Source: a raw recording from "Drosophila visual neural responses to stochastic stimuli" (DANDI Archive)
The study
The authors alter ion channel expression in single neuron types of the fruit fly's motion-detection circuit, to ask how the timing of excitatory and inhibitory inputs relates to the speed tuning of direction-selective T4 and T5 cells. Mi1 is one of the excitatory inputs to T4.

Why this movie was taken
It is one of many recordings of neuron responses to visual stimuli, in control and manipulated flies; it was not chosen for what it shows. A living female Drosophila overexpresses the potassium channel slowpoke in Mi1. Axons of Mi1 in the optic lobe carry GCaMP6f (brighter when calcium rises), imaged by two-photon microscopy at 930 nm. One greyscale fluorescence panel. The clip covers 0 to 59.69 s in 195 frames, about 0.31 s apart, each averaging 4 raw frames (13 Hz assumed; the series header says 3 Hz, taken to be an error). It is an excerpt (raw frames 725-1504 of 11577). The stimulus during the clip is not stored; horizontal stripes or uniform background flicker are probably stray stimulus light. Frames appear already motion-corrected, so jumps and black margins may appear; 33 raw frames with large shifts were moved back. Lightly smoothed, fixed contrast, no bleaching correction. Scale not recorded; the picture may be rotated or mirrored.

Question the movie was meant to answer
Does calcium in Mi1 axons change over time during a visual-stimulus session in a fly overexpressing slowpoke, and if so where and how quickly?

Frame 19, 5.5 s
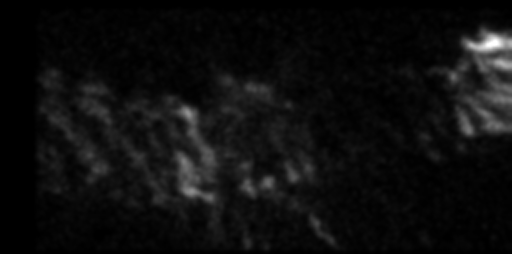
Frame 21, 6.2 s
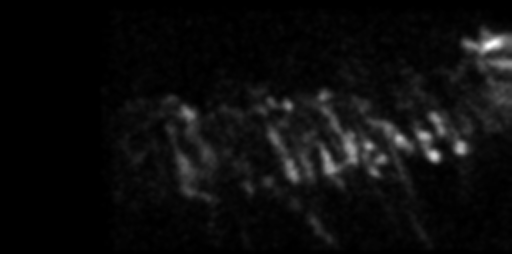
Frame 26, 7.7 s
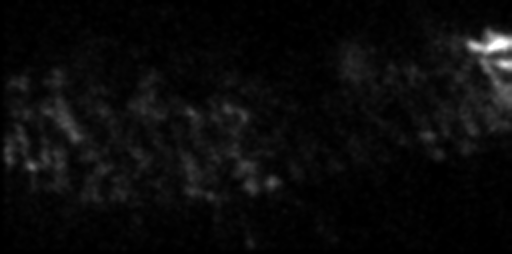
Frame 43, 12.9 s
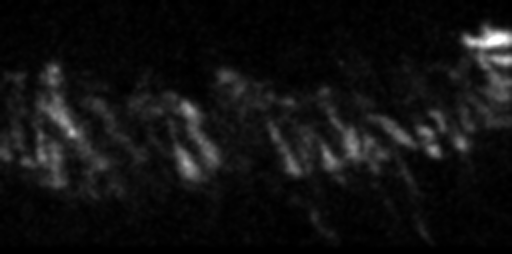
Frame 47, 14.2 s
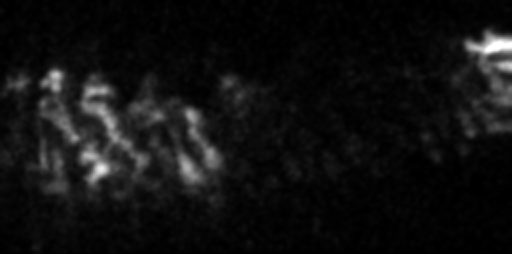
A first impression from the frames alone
The terminal cap lights up in waves but stays dark while its own shaft holds calcium for seconds. Seen: in the waves (4.9, 14.2, 44.0, 44.3 s) cap, shaft and opposite swelling are all bright. In the sustained episodes (22.8, 23.7, 49.2, 51.1, 52.0, 52.6 s) shaft and opposite swelling are bright, but the cap is nearly dark. At 34.8 s the cap is bright while the shaft is still weak, and at 13.5 s the shaft is on before the cap. The notes explain such lead and lag by giving the two ends to columns with different viewing points. That does not easily explain 52.0-52.6 s, when the shafts on both sides of the cap are active and the cap is silent. Known: Mi1 arborises in several medulla layers, and slowpoke is opened by calcium and depolarisation together. Inference: the layers may differ in calcium entry, inhibition or potassium current, so that one layer signals change and another signals level. A column above or below the imaged plane with a different receptive field remains a strong alternative.

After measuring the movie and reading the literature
Silent axon cap may belong to another column
In the fly's visual system, one arch-shaped axon ending lit up in all six passing waves of activity but stayed dark in all five episodes when the shaft beside it was active, most likely because the two belong to different cells that look at different points in space, although this could not be proved here.

Tests that would settle this come first: labelling single Mi1 cells, imaging a volume and mapping receptive fields with a known stimulus. None can be run on this clip. What follows is the best reading of one cap in one fly.

Mi1 cells are columnar neurons of the fly medulla, each viewing a small part of the visual field. The first reader saw a cap at one column's tip lighting up in waves but dark while its shaft held calcium, and suggested that layers of one cell may signal change and level separately.

The activity split is real. The cap fires in 6 of 6 main waves and stays dark in 5 of 5 sustained bouts of the swelling below, two of them longer than a second. Outside waves it passes 30% of its peak in 0 of 133 frames, against 27 for the shaft and 31 for the swelling. It is not absolutely silent: it reaches 20% at about 38 s. Four of five caps are active outside waves, so the layer as a whole does not behave this way.

The idea of two compartments with different kinetics fits poorly. In the three waves not preceded by sustained activity, the cap lags the swelling by 202 ms, leads it by 221 ms, then lags by 187 ms; against four separate parts of the column the sign pattern is the same. Simulated fixed delays with this frame averaging never produced such a spread. Different receptive fields would: waves cross the tissue both ways, as over a retinotopic map, and sustained activity is confined to single columns. A cap from a neighbouring, out-of-row column would also explain why shafts on either side can be active while it is dark. That cause is inferred, not seen.

Several results weaken it. The three clean waves all run left to right, so the reversal needs a sweep tilted off the visible row, which I could not measure. Two other cap-shaft pairs do not clearly reverse. Cap 5 does not share the offset seen in the other caps. Centroid and half-fall measures disagree in the three contaminated waves. Unmixing found no shaft of the cap's own. I therefore put the neighbouring-cell reading at about 75%, and one cell with unlike compartments at about 8%.

Motion correction, averaging and the 60 s excerpt can blur lags or miss rare cap activity, but are unlikely to create the split. No similar pair appeared in four testable movies with different stimulus epochs; the control is unusable, so nothing can be said of slowpoke.

The source paper was not readable. The nearest paper opened, PMC13211874, shows Mi1 transients and plateaus without this comparison. What remains is a caution: match receptive fields before comparing layers in one plane.

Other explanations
- Compartments of one Mi1 cell, wave-only cap and sustained shaft (the reader's layer, inhibition or slowpoke idea): about 8%. For: the cap sits on the shaft, slope falls 40-fold outside waves, and an order that depends on the sweep would save it. Against: sign reversal beyond simulated fixed lags; 4 of 5 caps are not silent.
- Another labelled cell type ending at the cap: about 10%. For: only this cap is so silent, and no Mi1 shaft for it was found. Against: it shares wave timing with Mi1 columns; not testable here.
- Threshold or indicator non-linearity: about 3%. For: the flat baseline. Against: cap at 0.061 or less while sw2 reaches 0.47, near its wave level (0.46-0.53).
- Focus, motion correction, averaging or excerpt: about 4%. Could distort lags; unlikely to make the split, which recurs in 6 waves and 5 bouts with column geometry kept. A 60 s excerpt may miss sustained cap activity, so 'never' cannot be claimed.

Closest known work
Nearest opened: PMC13211874 (passages read), GCaMP6f two-photon imaging of Mi1 with an onset transient then sustained plateau to full-field light, and tests of its temporal and spatial filters. Same: cell type, sensor, transient and plateau. Differs: no cap/shaft comparison in the passages read. What is left as new is only a caution that one plane can show a tip and a shaft with unlike activity.
- PMC8891015 (opened, passages): Mi1 spatial receptive fields by white noise and moving edges; electrophysiology.
- PMC6079023 (opened, passages): Mi1 calcium pooled over M8-10, ex vivo.
- PMC5435463 (opened, passages): Mi1-T4 connectome; anatomy only.
- PMC5606228: lead from memory, could not be opened, not used.

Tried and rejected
- NMF/NNLS search for a separate shaft of the cap: none found; counts against the main reading.
- Low2 as the cap's lower end: lags place it far right of the cap (0.51 against -0.08).
- General claim that all caps share an offset: dropped; cap 5 near zero, and the two other cap-shaft pairs do not clearly reverse.
- Lags from all six waves as proof of reversal: dropped; three follow sustained activity and the measures disagree. Replaced by half-rise in three clean waves, with a fixed-lag simulation (the final table of that script failed after these results printed).
- Layer-wide phasic rule: rejected, 4 of 5 caps are active outside waves.
- Control comparison: movie unusable.

